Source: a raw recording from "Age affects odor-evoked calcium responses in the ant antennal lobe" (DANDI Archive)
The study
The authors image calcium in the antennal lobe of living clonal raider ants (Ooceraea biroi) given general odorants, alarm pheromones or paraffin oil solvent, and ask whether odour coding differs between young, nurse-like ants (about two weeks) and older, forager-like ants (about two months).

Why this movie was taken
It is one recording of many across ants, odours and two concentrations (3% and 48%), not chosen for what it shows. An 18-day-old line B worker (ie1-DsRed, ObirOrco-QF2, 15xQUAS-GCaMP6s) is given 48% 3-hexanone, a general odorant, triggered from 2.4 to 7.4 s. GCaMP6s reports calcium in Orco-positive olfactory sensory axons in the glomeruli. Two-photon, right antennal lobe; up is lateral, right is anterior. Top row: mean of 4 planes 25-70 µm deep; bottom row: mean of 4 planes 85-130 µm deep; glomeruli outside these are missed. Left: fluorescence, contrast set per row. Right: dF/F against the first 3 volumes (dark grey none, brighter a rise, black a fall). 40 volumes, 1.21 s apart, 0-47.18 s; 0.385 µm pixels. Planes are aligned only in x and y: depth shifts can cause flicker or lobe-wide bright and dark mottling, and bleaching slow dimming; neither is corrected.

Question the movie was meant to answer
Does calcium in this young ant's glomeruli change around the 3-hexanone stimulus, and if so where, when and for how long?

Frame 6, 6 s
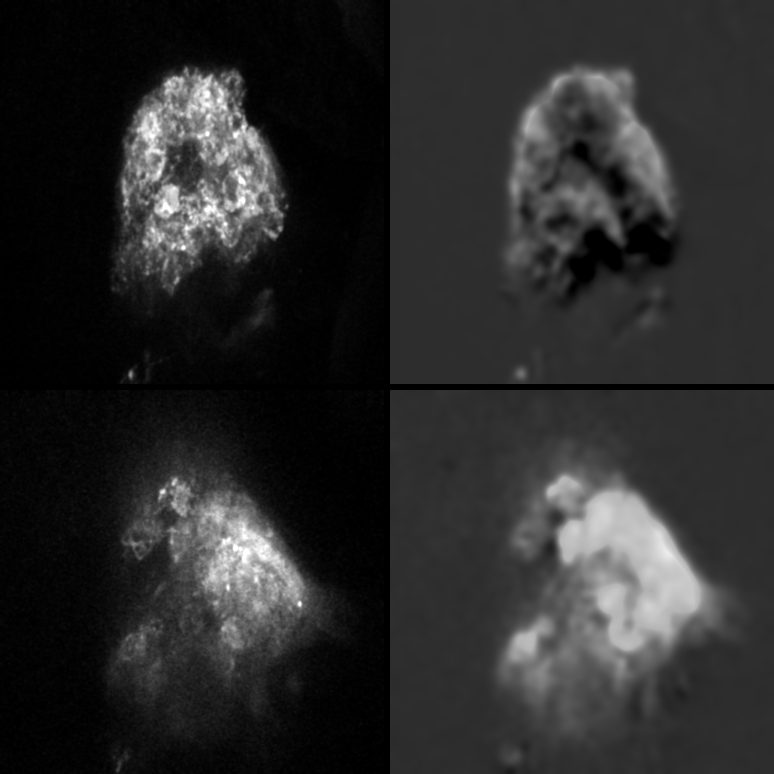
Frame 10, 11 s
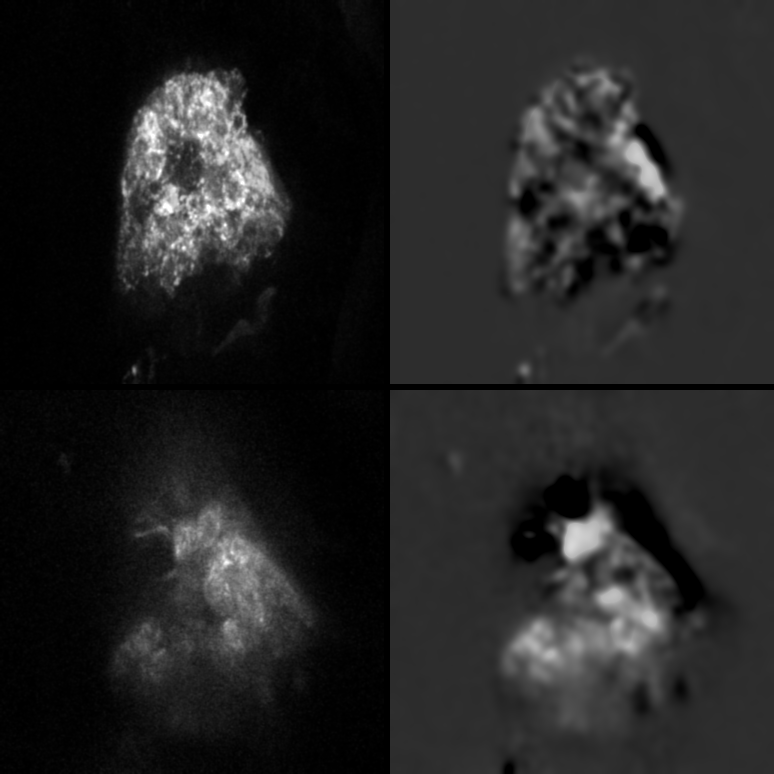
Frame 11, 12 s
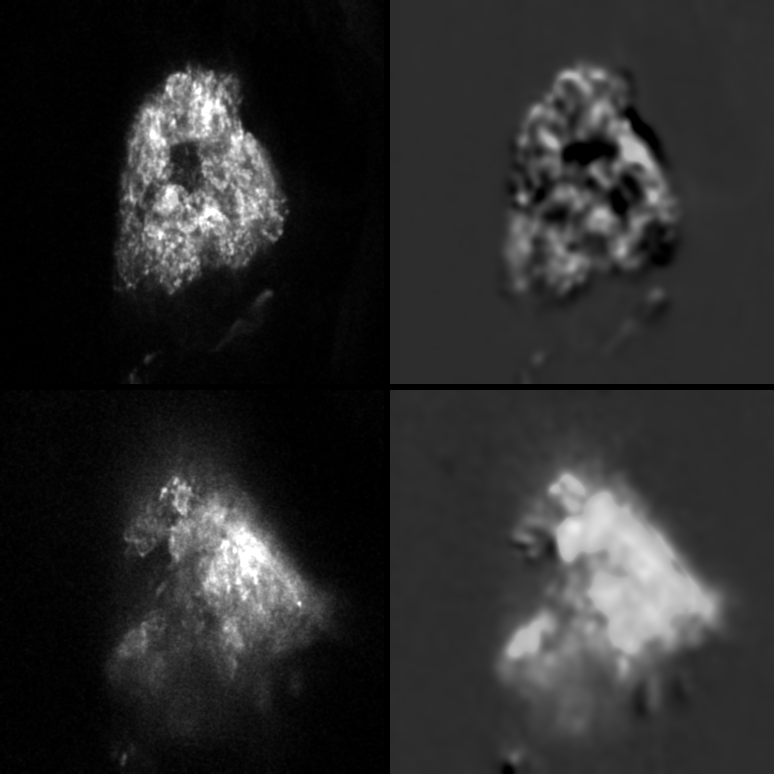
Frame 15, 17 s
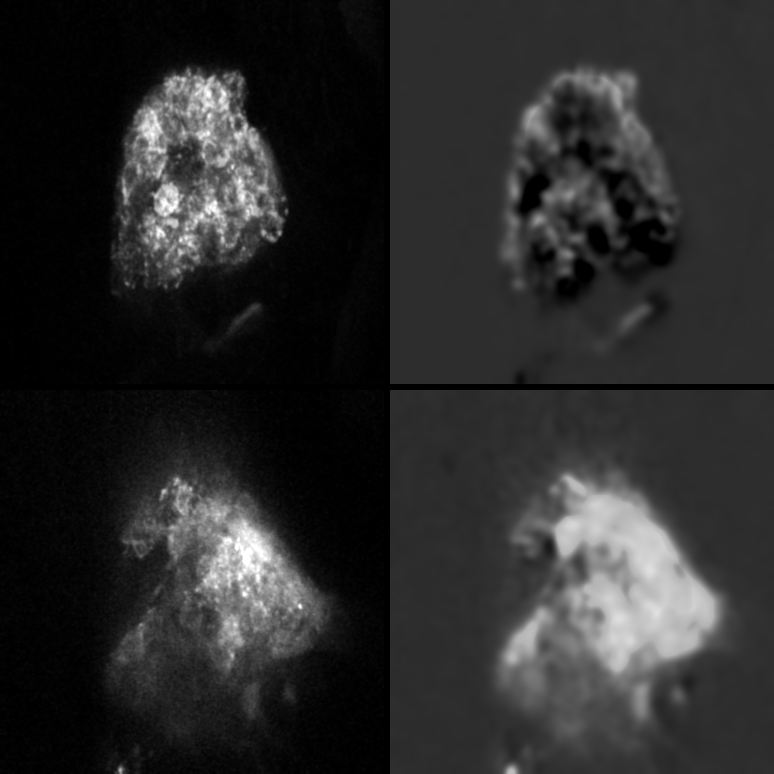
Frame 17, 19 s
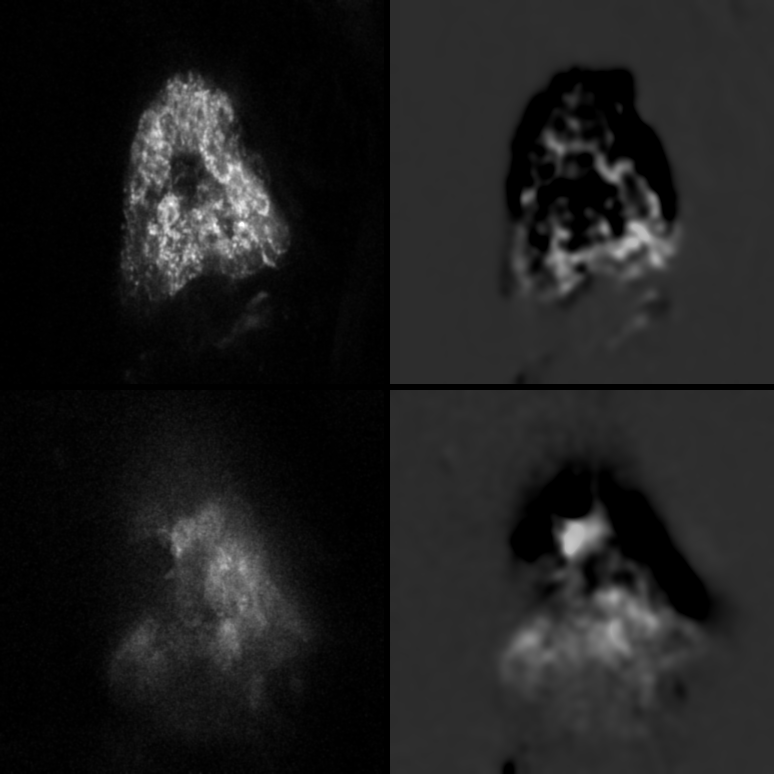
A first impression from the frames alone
Sensory-axon calcium keeps rising past odour offset and takes about 20 s to clear. Seen: the terminals rise from 5 s, peak at about 10 s (trigger ends 7.4 s), are near half by 18-20 s and near rest by about 30 s. Rough position matches (12, 23 and 46 s) show the same loss. Established: single-spike GCaMP6s decay in other neurons is much faster. Inference: lingering odour, persistent firing or slow calcium extrusion in this young ant's terminals.

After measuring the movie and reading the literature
Ant smell-nerve calcium fades slowly after strong odour
In all 4 recordings (3 young ants) given a five-second puff of one very concentrated odour, calcium in the smell-nerve endings took more than ten seconds to fall by half, but whether the odour lingers, the nerves keep firing or calcium clears slowly was not tested.

Untested first. No odour trace at the antenna, firing record, solvent trial, short pulse or old-ant 3-hexanone movie was available, so the cause of the tail is not established.

What is seen. In this 18-day-old ant, sensory-axon terminals in the deep antennal lobe brighten after 48% 3-hexanone. Nothing has happened at 3.6 s; dF/F is 0.6 at 4.8 s, 1.7 at 7.3 s and 2.2 at 9.7 s, then halves by about 20 s. Of 40 regions, 39 are higher at 9.7 than at 7.3 s. The brain jumps in depth in at least nine volumes, so I compared each volume with its best-matched late one; the slow fall survives, tau near 11 s. The peak is bounded only to about 9.7-13 s.

Repeats. All 4 of 4 recordings with this odour (3 young ants) clear slowly, with half-fall at 20.6, 24.2, 26.6 and 27.8 s; 122 of 130 regions take past 15 s. Two recordings hold still, so neither depth motion nor plane averaging creates the decay, though averaging mixes terminals. Return to rest near 30 s is not general: the other three are still 0.2-0.4 dF/F up at 42-46 s. Two alarm-pheromone movies give weak, sparse responses. In the same ant these clear somewhat sooner or similarly (15.7 or 19.4 s, depending on regions), too noisy to decide anything.

What it may mean. 'Rising past offset' is largely a clock problem. The record gives a 3 s lag, so the pulse ends nearer 8-9.7 s. A 5 s input with slow decay describes 3 of 4 recordings; the same ant's other trial peaks at 14.5 s and needs about 10 s of drive. Against sensor saturation, half-fall shows no clear relation to amplitude. Against one fixed extrusion rate, two trials of one ant differ by 7 s (inference; variable state is possible). Lingering odour, prolonged firing and slow clearance remain mixed.

Source and literature. The authors measure peak at frames 9-14, integrate to frame 40, report very broad 3-hexanone responses in young ants and compare decline in one glomerulus; the Fig. 4 caption suggests such traces are plotted. Nearest opened result: in flies, high-dose odour gives firing lasting seconds past the pulse and prolonged terminal calcium. Odour offsets elsewhere are under about a second, which counts against, but does not exclude, lingering odour here. What is left as new is a lobe-wide decay number in 3 ants.

Verdict. Real and repeatable within 4 recordings, expected for a strong stimulus and slow sensor, cause unassigned.

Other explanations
(a) Depth motion or bleaching fakes the decay: under 3%. Against: matched-pose result; pose-stable other2 and other3 show it; bleach correction lengthens the tail, not shortens it. 
(b) Lingering odour in tubing or on the antenna, main cause: about 35%. For: 48% odour in a shared manifold, trial-to-trial difference in one ant. Against: published offset times in other rigs are 30 ms to 1 s. Untested here. 
(c) Prolonged receptor-neuron firing at high dose: about 30%. For: known in Drosophila. Against: those tails last several seconds. Untested here. 
(d) Slow calcium extrusion or GCaMP6s clearance/saturation: about 30%. For: long integration fits the traces in 3 of 4 recordings. Against saturation: half-fall does not rise clearly with amplitude across regions (raw rho 0.06, -0.15, 0.41, 0.19; all p>0.07). Against a fixed rate: half-fall 20.6 and 27.8 s in two trials of the same ant. The same-ant pheromone movie does not settle it: median half-fall 15.7 s in 15 regions, later than 15 s in 8 of 15, but 19.4 s with another region choice. 
(e) Air puff or solvent: under 5%. Against: the paper reports constant baseline to paraffin oil in each ant; deep area responding was at most 0.045 in 2 pheromone movies vs 0.64-0.90 in 4 of 4 3-hexanone movies. No solvent movie examined.

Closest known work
Nearest opened: PMC4994068, Drosophila: high-dose ethyl butyrate gives sensory firing for several seconds after the pulse, with an odour-detector check, and 'substantially prolonged Ca2+ kinetics' in terminals. Same: high dose, tail after offset. Differs: species, odour, 1 s pulse, shorter tail. 
PMC11265976 (opened), source paper: same odour, age and sensor, late peak window, one decay comparison. 
What is left as new: only a lobe-wide decay number (half-fall about 20-28 s) in 3 young ants, 4 recordings, without a cause. 
PMC5960692 (opened), Drosophila: a 'prolonged' class of sensory-axon calcium is common after 10 s odours, with near-rectangular pulses; most positive responses reach baseline within the 20 s recording. 
PMC6581506 (opened), Drosophila: terminal calcium sustained during odour; not about tails. 
PMC6890726 (opened), review: odour offset depends on the compound, 30 ms to 1 s. 
PMC13733831 (opened, only a short excerpt returned): spontaneous calcium in pupae of this ant. 
PMC3414785 (not opened, search hit): esterase-6 and signal termination. 
PMC10334690 (not readable; guessed from memory as the earlier ant imaging paper).

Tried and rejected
Could not be run: odour trace, sensillum recording, solvent, short pulse, low dose, old-ant 3-hexanone. 
Projection, averaging, excerpting: each row averages 4 planes 15 um apart, so glomeruli and scattered light mix, and depth jumps change which tissue is averaged. This makes the flicker and blurs which terminals respond; it could merge fast and slow terminals, so region time constants are mixtures. It cannot create the slow fall in the two pose-stable movies. The fixed 47 s excerpt and 3-volume baseline limit any statement on full return to rest. Clipping: at most 0.5% of deep-slab pixels at or above 250. 
Bleaching: the shallow slab ends at 0.67-0.90 of its start (depth also contributes); this correction moves the median half-fall by 0-3 s, always later or unchanged in the 3-hexanone movies, and leaves 2 of 30 other6 regions never halving. An earlier correction in a check assumed full return to rest and was applied to main, other4 and other6 only. 
Box-input fits: duration, onset and tau trade off, and one free fit was worse than its restricted version, so tau is descriptive. 
other5 (old ant, 4-methyl-3-heptanol): tiny slow rises, with pose falling to about 0.90 around 25-31 s; not used. 
Region choice matters: main half-fall 20.6 s with 8 regions, 19.4 s with 40. Trial order within the ant not determined.

